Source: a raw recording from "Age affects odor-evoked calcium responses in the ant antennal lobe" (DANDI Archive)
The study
The authors image calcium in the antennal lobe of living clonal raider ants (Ooceraea biroi) during odour stimulation, and ask whether odour coding differs between young, nurse-like ants (about two weeks old) and older, forager-like ants (about two months old). Stimuli are five general odorants, two alarm pheromones, or paraffin oil solvent.

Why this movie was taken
It is one trial of many in that comparison: a 16-day-old worker given 48% isopropanol, a general odorant, triggered from 2.4 to 7.4 s. GCaMP6s in Orco-positive olfactory sensory neurons reports calcium in their axons in the glomeruli. Right antennal lobe, two-photon; up is lateral and right anterior, though the picture may be rotated or mirrored. Top row: mean of 4 planes 25-70 µm deep; bottom row: mean of 4 planes 85-130 µm deep. Left: fluorescence, contrast set separately per row. Right: dF/F against the first 3 volumes (dark grey no change, brighter a rise, black a fall). 40 volumes, 1.21 s apart, 0-47.18 s; 0.385 µm per pixel. Only 8 of 33 planes are used, so some glomeruli are missed. Planes were aligned in x and y only; depth shifts can cause flicker or lobe-wide mottling, and bleaching slow dimming.

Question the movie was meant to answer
Does calcium in the antennal lobe change around the isopropanol stimulus, and if so where, when and for how long, as distinct from movement or bleaching?

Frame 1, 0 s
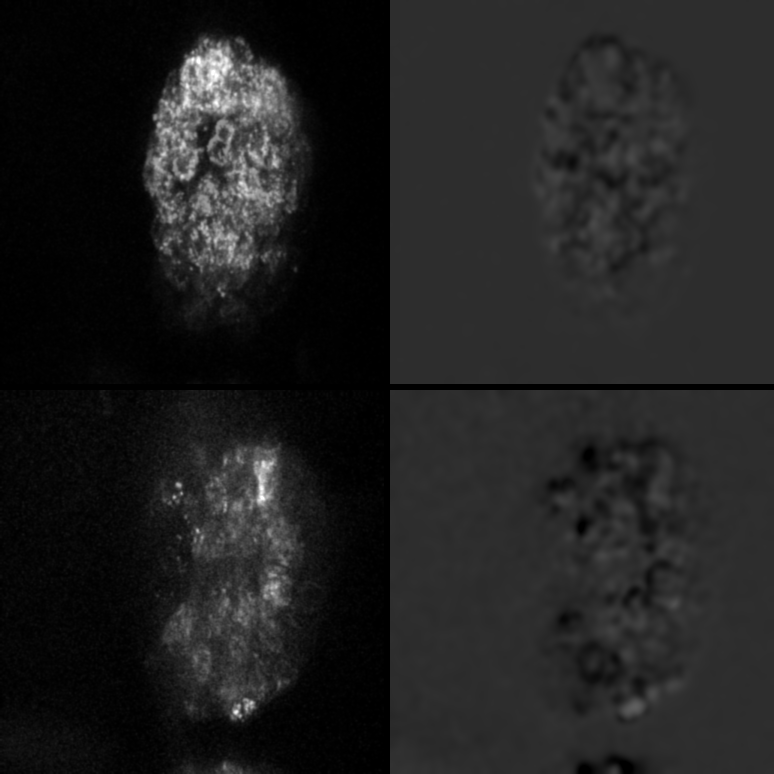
The antennal lobe is resting before odour arrives, 2.4 s ahead of the isopropanol. It is the ant's first olfactory relay: sensory neurons in the antenna, each typically expressing one odorant receptor with the co-receptor Orco, send axons here, and those sharing a receptor generally converge on one glomerulus. Clonal raider ants have about 500 glomeruli. Odour binding depolarises the neurons, spikes reach the terminals, and calcium entering there drives transmitter release onto projection neurons and local interneurons. GCaMP6s reports that presynaptic calcium, so the trial asks which glomeruli isopropanol recruits, and for how long.

Sensory terminals pack the superficial lobe, and some form hollow rings near its centre, probably glomeruli whose axons end mainly in the outer rim. Deeper, labelling is patchier, with a strong elongated strip at one end that could be an axon bundle or a densely innervated glomerulus. Resting brightness reflects sensor amount and axon density as well as calcium, so these structures need not be active.

The dF/F maps show only weak mottling, with small dark spots and a slightly raised patch at one deep edge. Because this volume belongs to its own baseline, these are most likely small depth shifts or noise; no glomerulus shows a convincing calcium rise.

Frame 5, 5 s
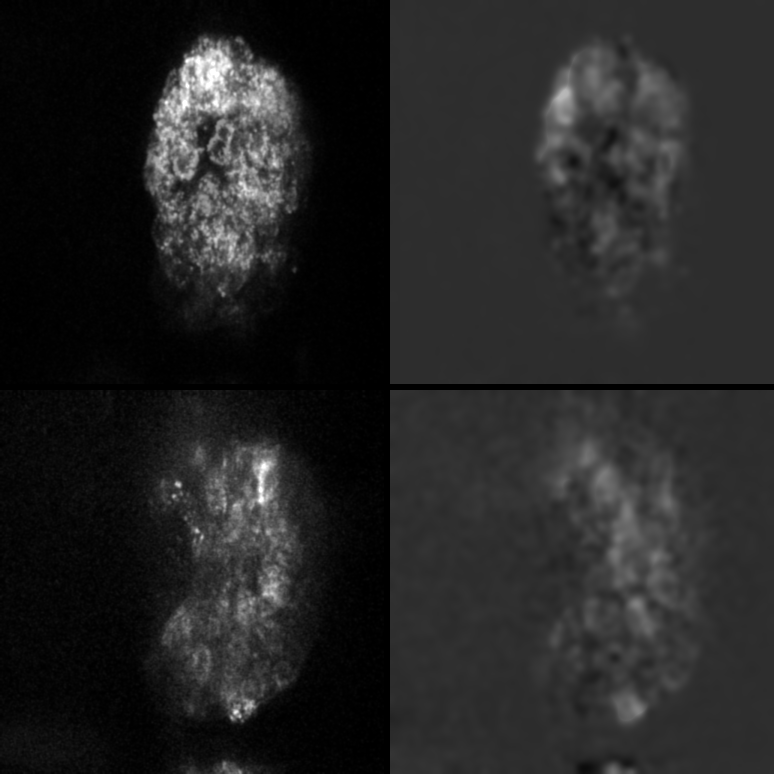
Sensory axons at both depths of the antennal lobe begin responding to isopropanol by 5 s, about 2.4 s after the trigger. The preceding volume, already inside the stimulus window, shows no coherent rise, so the onset falls within roughly one volume. The lag could combine odour travel to the antenna and slow GCaMP6s accumulation.

The strongest early signal is superficial: a patch along one flank is already up by more than half, with broad weaker rises at that end of the lobe and along the opposite flank. The deep lobe rises faintly in a broad band with several brighter, glomerulus-sized patches. Each level gains 12-14% on average. The central superficial lobe stays flat or darker, which argues against a uniform brightening. Neurons carrying several receptor types are probably recruited, though plane averaging and out-of-focus light blur glomerular borders.

Movement is a weak rival for the superficial rise: the rings changed shape at 2–4 s without any net brightening there, and have now returned close to their resting form just as the signal appears. The bright spot at the deep edge flipped from raised to dark around the trigger, so its rise now is not reliable evidence.

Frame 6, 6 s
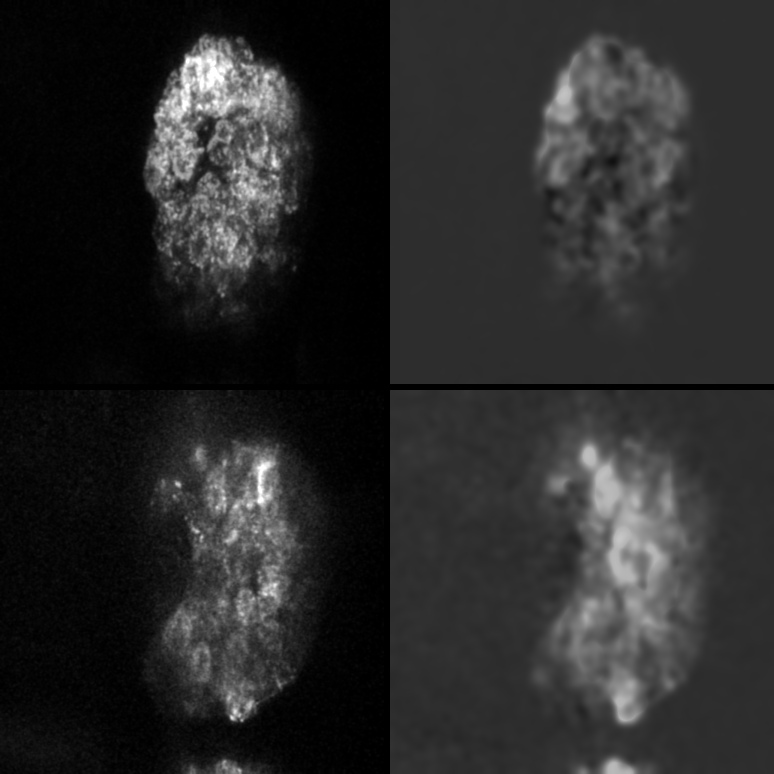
Isopropanol is now driving calcium into sensory terminals throughout the imaged lobe, most strongly in particular deep territories, while the odour is still on. The chain of deep patches that was faint at 5 s has brightened sharply in the same places: an oval toward one end of the deep lobe and a ring farther along the band both more than double their rise. Growth in fixed, glomerulus-sized territories is hard to explain by movement alone and strengthens the case for odour-evoked input. Continued spiking and slow GCaMP6s accumulation probably both contribute to the climb. The ring could be one glomerulus with rim-weighted axons, or several responders around a weaker neighbour.

The superficial flank patch climbs further, and weaker rises now cover more than half of the superficial lobe, around a flat or dark centre. The response is relatively larger in the deep planes, partly because their resting fluorescence is much lower.

The rest of the deep lobe rises more weakly, and out-of-focus light probably adds to it. The small bright spot at the lobe's very end is less trustworthy: it also rose at 2 s, when the lobe was displaced before any response, and the separate bright object beyond the lobe's edge did the same, so a depth shift probably contributes to both.

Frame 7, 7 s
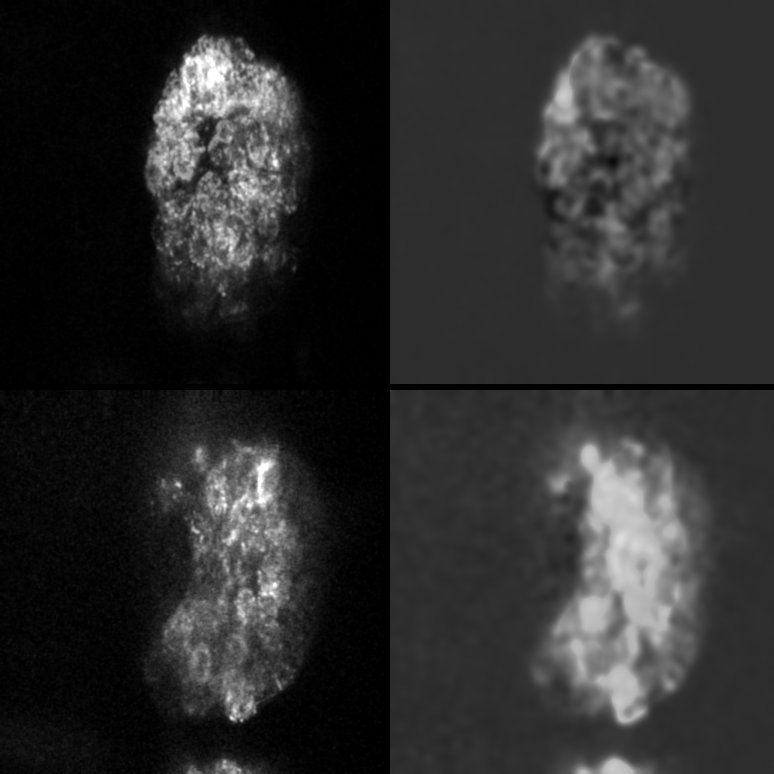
Calcium is still building in the deep sensory terminals just before the isopropanol is due to end at 7.4 s, and the response has strengthened across the whole deep lobe. The larger oval and the ring now merge into one strong band along the lobe. The ring's interior has largely filled, leaving a small weaker core, so it was partly a matter of timing or strength rather than a fixed rim pattern. Across a darker gap, a compact, glomerulus-sized patch has doubled its rise since 6 s.

These later territories may receive neurons with lower isopropanol sensitivity, or ones that were already active but needed time for calcium and GCaMP6s signal to accumulate. Blur from plane averaging probably helps fuse neighbours, so the band cannot be counted as one glomerulus.

The superficial lobe also keeps rising, by a smaller fraction: its flank patch is still the strongest spot, weaker rises cover about two-thirds of the lobe, and only the centre stays dark. The object beyond the lobe brightens too, so some depth drift may accompany the response, but drift does not explain why the compact patch and the ring's core climb more steeply than their surroundings.

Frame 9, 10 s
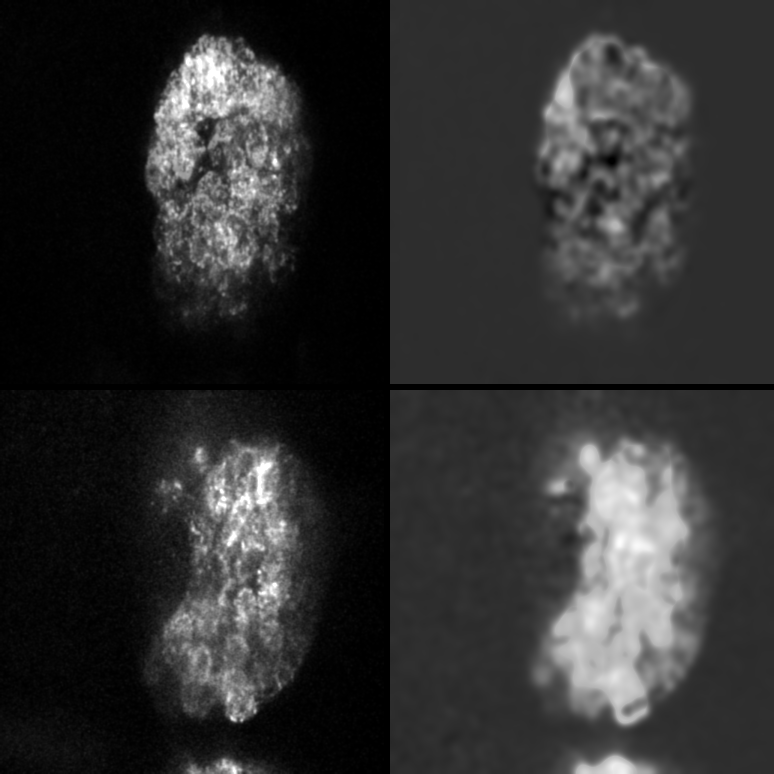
The deep sensory terminals keep gaining calcium after the isopropanol trigger ends at 7.4 s. Most of the spread comes by 8 s: the ring's weak core has largely filled, the once-isolated compact patch has joined neighbouring territories, and terminals along the outer flank have risen. By 10 s expansion has slowed and the deep lobe averages about twice its resting fluorescence, while the middle of the main band still strengthens.

Indicator decay alone cannot produce a further rise. Onset lagged the trigger by roughly 1–2.4 s, so a similar delay at odour-off could keep the antenna stimulated until about 8.5–10 s; lingering odour, continued firing and slow GCaMP6s kinetics probably add to this. In flies, calcium in olfactory sensory axons can also outlast the odour (PMC5960692).

The superficial terminals reach their own peak at 8–10 s, nearly 30% above rest on average and raised across most of the lobe, with the flank patch strongest and a dark spot at the centre. The response is therefore larger relative to rest in the deep planes, but not confined to them. Scattered light probably exaggerates the spread, since a faint halo grows around the deep lobe. The object beyond the lobe nearly doubles its rise as superficial rings gradually change shape, so slow depth drift is also under way. Narrow weaker gaps still separate some deep territories.

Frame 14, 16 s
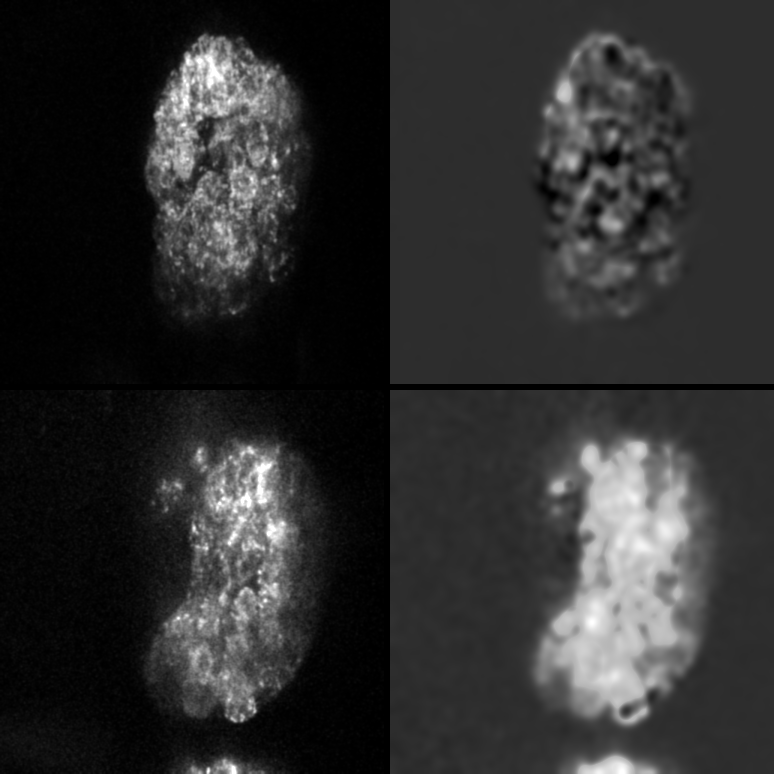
The deep sensory terminals hold their calcium on a plateau, with no clear recovery more than 8 s after the isopropanol trigger ended, while the superficial terminals have already started to recover. In the deep lobe the middle of the main band eases slightly, while a patch nearer the other end of the lobe and one on the outer flank strengthen gradually, so the flat average hides opposite local trends. GCaMP6s normally falls within a few seconds once firing stops, so concentrated odour lingering at the antenna or prolonged firing probably contributes.

The plateau is not purely calcium, however. Deep contours shift, dim round glomeruli emerge at one end, and superficial rings become sharper, pointing to slow depth drift. The object beyond the lobe also stays raised, which fits the same drift.

In the superficial lobe, the mean rise falls from nearly 30% to under 20% above rest and the flank patch shrinks to a compact spot. Calcium there is probably being cleared as firing wanes, with bleaching adding to the fall; the mottling that deepens at fixed places fits drift better than odour-evoked inhibition.

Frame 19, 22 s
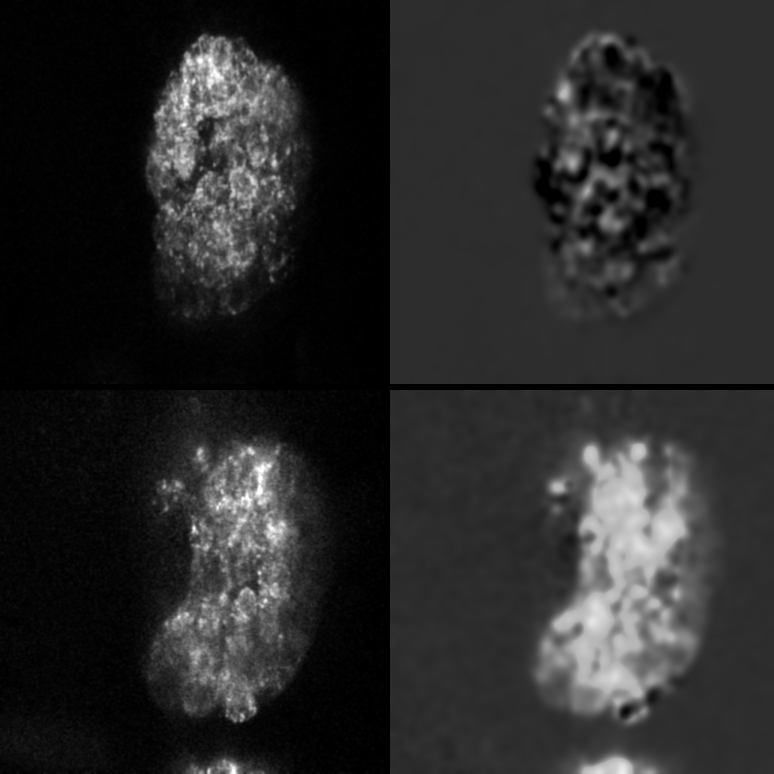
The deep sensory terminals have begun a slow recovery, their calcium signal falling by about a quarter from 16 to 22 s, though most stay well above baseline some 15 s after the isopropanol trigger ended. The late-strengthening patches dim too, and weaker gaps reopen between glomerulus-sized territories, most clearly along the outer flank, while the main band fades less. Probably firing is dwindling as odour clears, letting pumps and exchangers remove calcium from the terminals; weakly driven territories would drop out first, and less scattered light would sharpen the borders.

Deep anatomy holds its shape over this interval, so fresh movement is a poor explanation. Small spots at the lobe's end and the labelled cluster beside it stay raised, probably a lasting offset from earlier drift.

The superficial terminals recover further ahead: their average returns to about its resting level by 22 s, leaving a small raised flank spot among spreading dark mottling, especially along the opposite flank. Bleaching contributes, since a paraffin-oil trial in the same ant dims by about 12% over the same time, so neither recovery rate is purely calcium clearance. The deep loss from 16 to 22 s is many times larger than bleaching could give.

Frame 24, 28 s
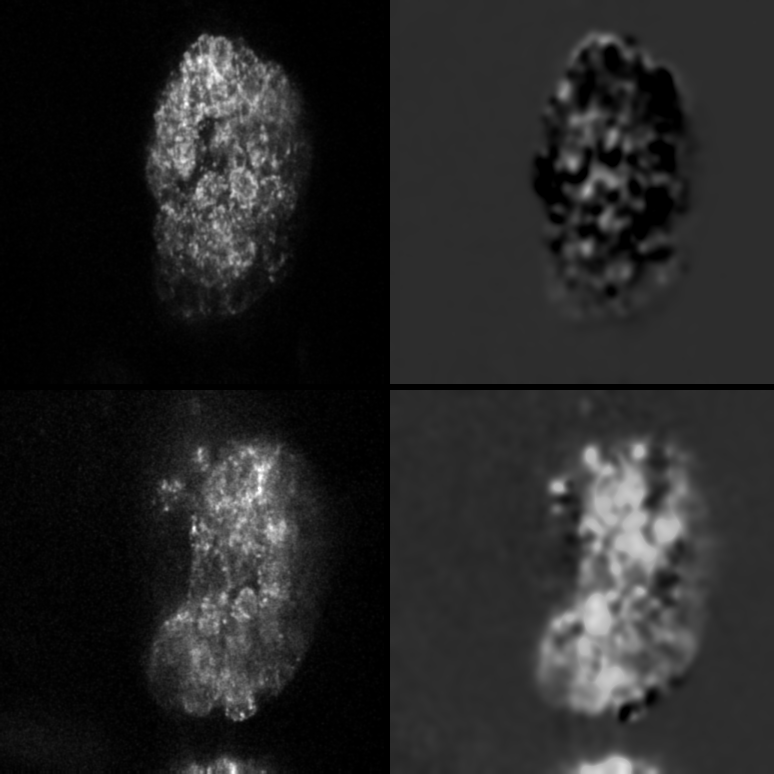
The deep sensory terminals keep losing calcium, gradually and unevenly, so about 20 s after the isopropanol trigger ended the response is breaking up into separate glomerulus-sized territories. The main band dims and splits as weaker gaps widen within it, while a compact patch on the outer flank, an oval in the broader part of the lobe and parts of the band remain clearly raised. These probably belong to neurons still firing at low rates or to terminals that reached higher calcium, though a residual depth offset may inflate some.

Deep anatomy holds its shape, and neighbouring territories fade by different amounts, so calcium clearance explains the pattern better than new movement or uniform bleaching. Bleaching probably still adds to it: gaps on the outer flank now fall below baseline, and superficial darkening deepens with no visible change of shape. The superficial flank spot has almost disappeared. The object beyond the lobe and the small spots at its end barely fade, as expected of a lasting depth offset.

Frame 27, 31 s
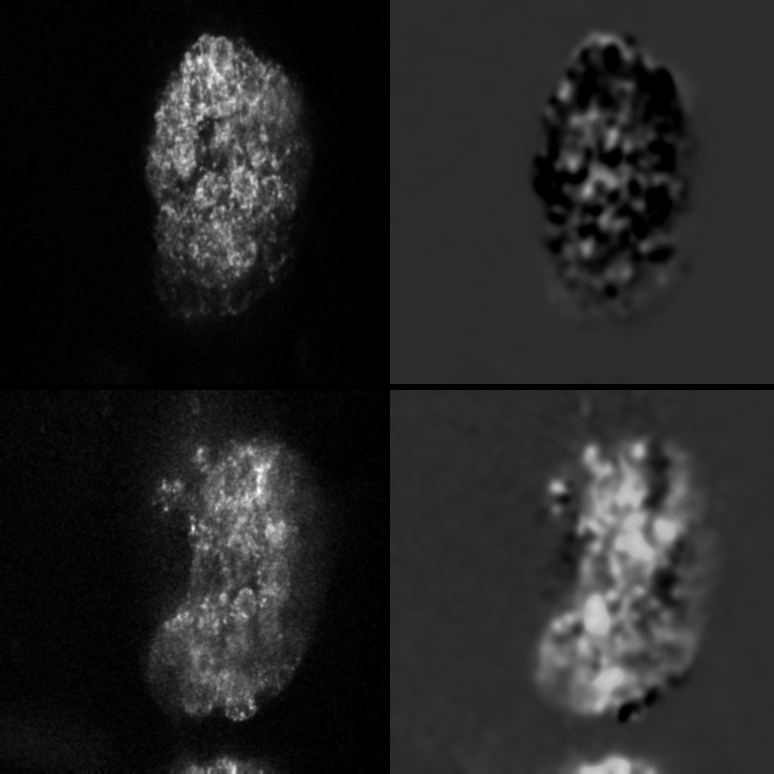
Calcium clearance from the deep sensory terminals continues, slowly and selectively, about 24 s after the isopropanol trigger ended. The weak rise in the broader part of the lobe and the band's end nearest the small spots lose most, so the responders stand out as a few islands: the oval, the band's middle, the compact outer-flank patch and a patch at the far edge. The oval fades least, staying at more than twice its resting fluorescence. These terminals probably still receive residual firing or started from higher calcium, although a depth offset could prolong the signal.

The superficial terminals barely change over the same 3–4 s, with the same dark mottling and no new response. Bleaching or drift alone is therefore a weaker explanation for the deep decline, though black areas cannot show further loss. The small spots at the deep end dim slightly but unevenly between volumes, so they are not a perfectly stable offset.

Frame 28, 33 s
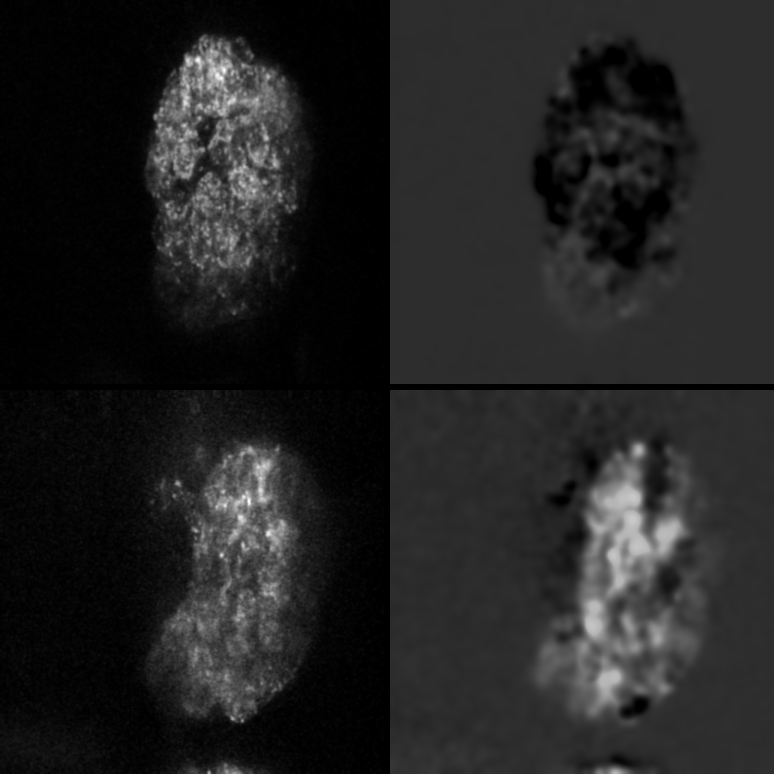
The antennal lobe shifts in depth between 31 and 33 s, so the abrupt part of this change is not calcium. Both levels change anatomy together: superficial rings that had sharpened lose their outlines while the dark gaps between glomeruli open into a longer cleft, and deep terminals form new streaks and clumps. The shift is a return toward the pre-response position, and the superficial pattern now closely matches the one held at 2–4 s. The small spots at the deep end and the labelled cluster beside it flip from raised to dark, and the object beyond the lobe dims to near baseline. Such simultaneous reversals in unrelated structures fit tissue displacement, probably from the ant's own movement, and show that those earlier rises were largely positional.

The oval's shrinkage and the new bright patch near the band's end therefore should not be read as sudden clearance or a second response. The middle of the band, the compact outer-flank patch and the far-edge patch remain raised in roughly the same territories, and the deep lobe as a whole is still about 30% brighter than at 2–4 s. Because the tissue now lies nearer its pre-response depth, this is better evidence for residual calcium about 25 s after the trigger ended than the earlier map was. The superficial lobe is about 15% dimmer than at 2–4 s, as bleaching would leave it.

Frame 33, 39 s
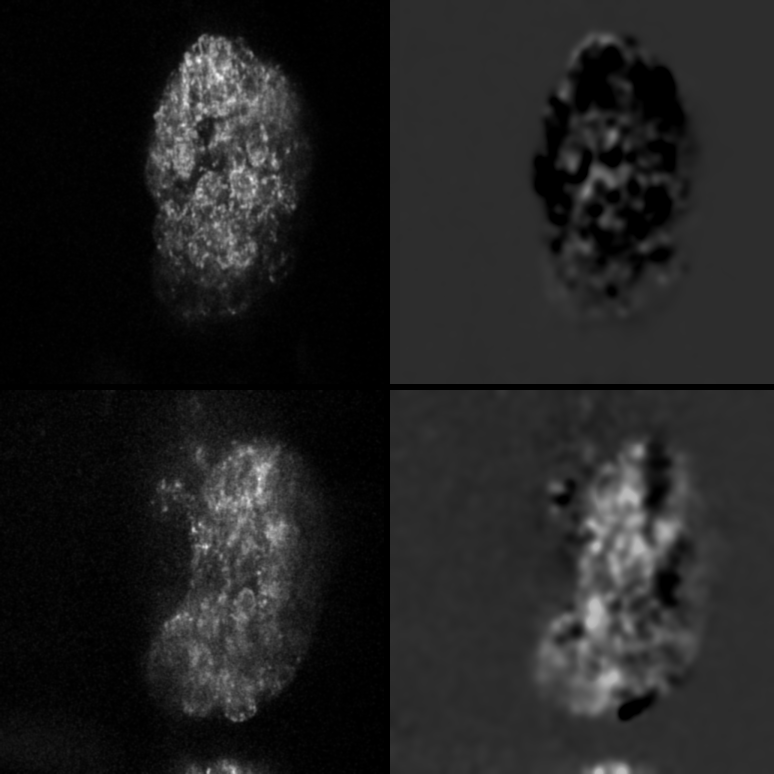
The antennal lobe shifts again in depth between 34 and 35 s, moving away from its pre-odour position, so the abrupt part of this interval is mostly movement. Superficial glomerular rings regain their outlines, the weak rise at one superficial end fades, the dark fringe around the object beyond the lobe disappears, and small round outlines sharpen in the broad deep part. The return is only partial: the spot at the deep end comes back just above baseline rather than to its former brightness, and the labelled cluster stays largely dark.

After 35 s the anatomy is steadier, and the deep sensory terminals fade slowly. The middle of the band and the compact outer-flank patch dim but remain raised about 31 s after the trigger ended, while an elongated spot on the concave flank, what remains of the oval, changes least. Falling presynaptic calcium, as firing wanes, probably contributes, with bleaching and the changed depth making its rate uncertain. The patch near the band's end that appeared at 33 s shrinks, supporting a positional origin. No superficial territory shows a convincing new response.

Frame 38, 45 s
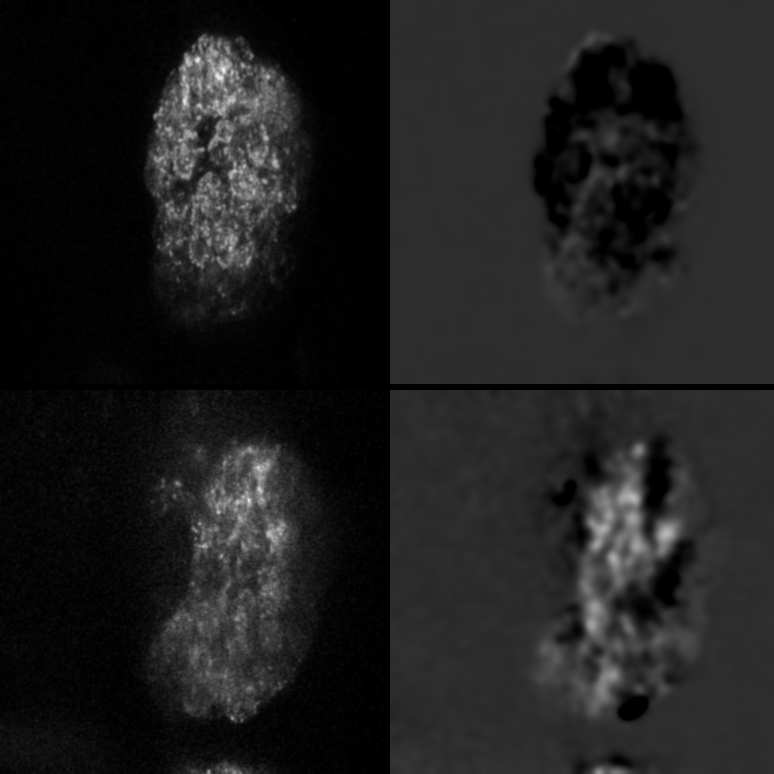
The antennal lobe shifts in depth again between 42 and 44 s and stays displaced at 45 s, so the abrupt part of this change is tissue movement rather than calcium. It resembles the 33 s shift and again brings the lobe closer to its pre-response position: superficial glomerular rings blur as the gap between them opens, the dark fringe returns around the object beyond the lobe, and round outlines fade in the broad deep part. The labelled cluster loses its remaining bright spot at the same step.

Before that, from 39 to 42 s, the anatomy is steady and the deep sensory terminals keep fading, at about 2 percentage points per second, much the same pace as from 35 to 39 s. Calcium clearance therefore still seems to be running more than half a minute after odour-off, since bleaching is slower than this. The middle of the band and the compact outer-flank patch survive both positions about 38 s after the trigger ended, making them the best candidates for lingering isopropanol-evoked calcium, though not proof. The elongated concave-flank spot weakens with the shift, so its steadiness at 39 s was probably partly positional. The superficial terminals show no convincing late response.

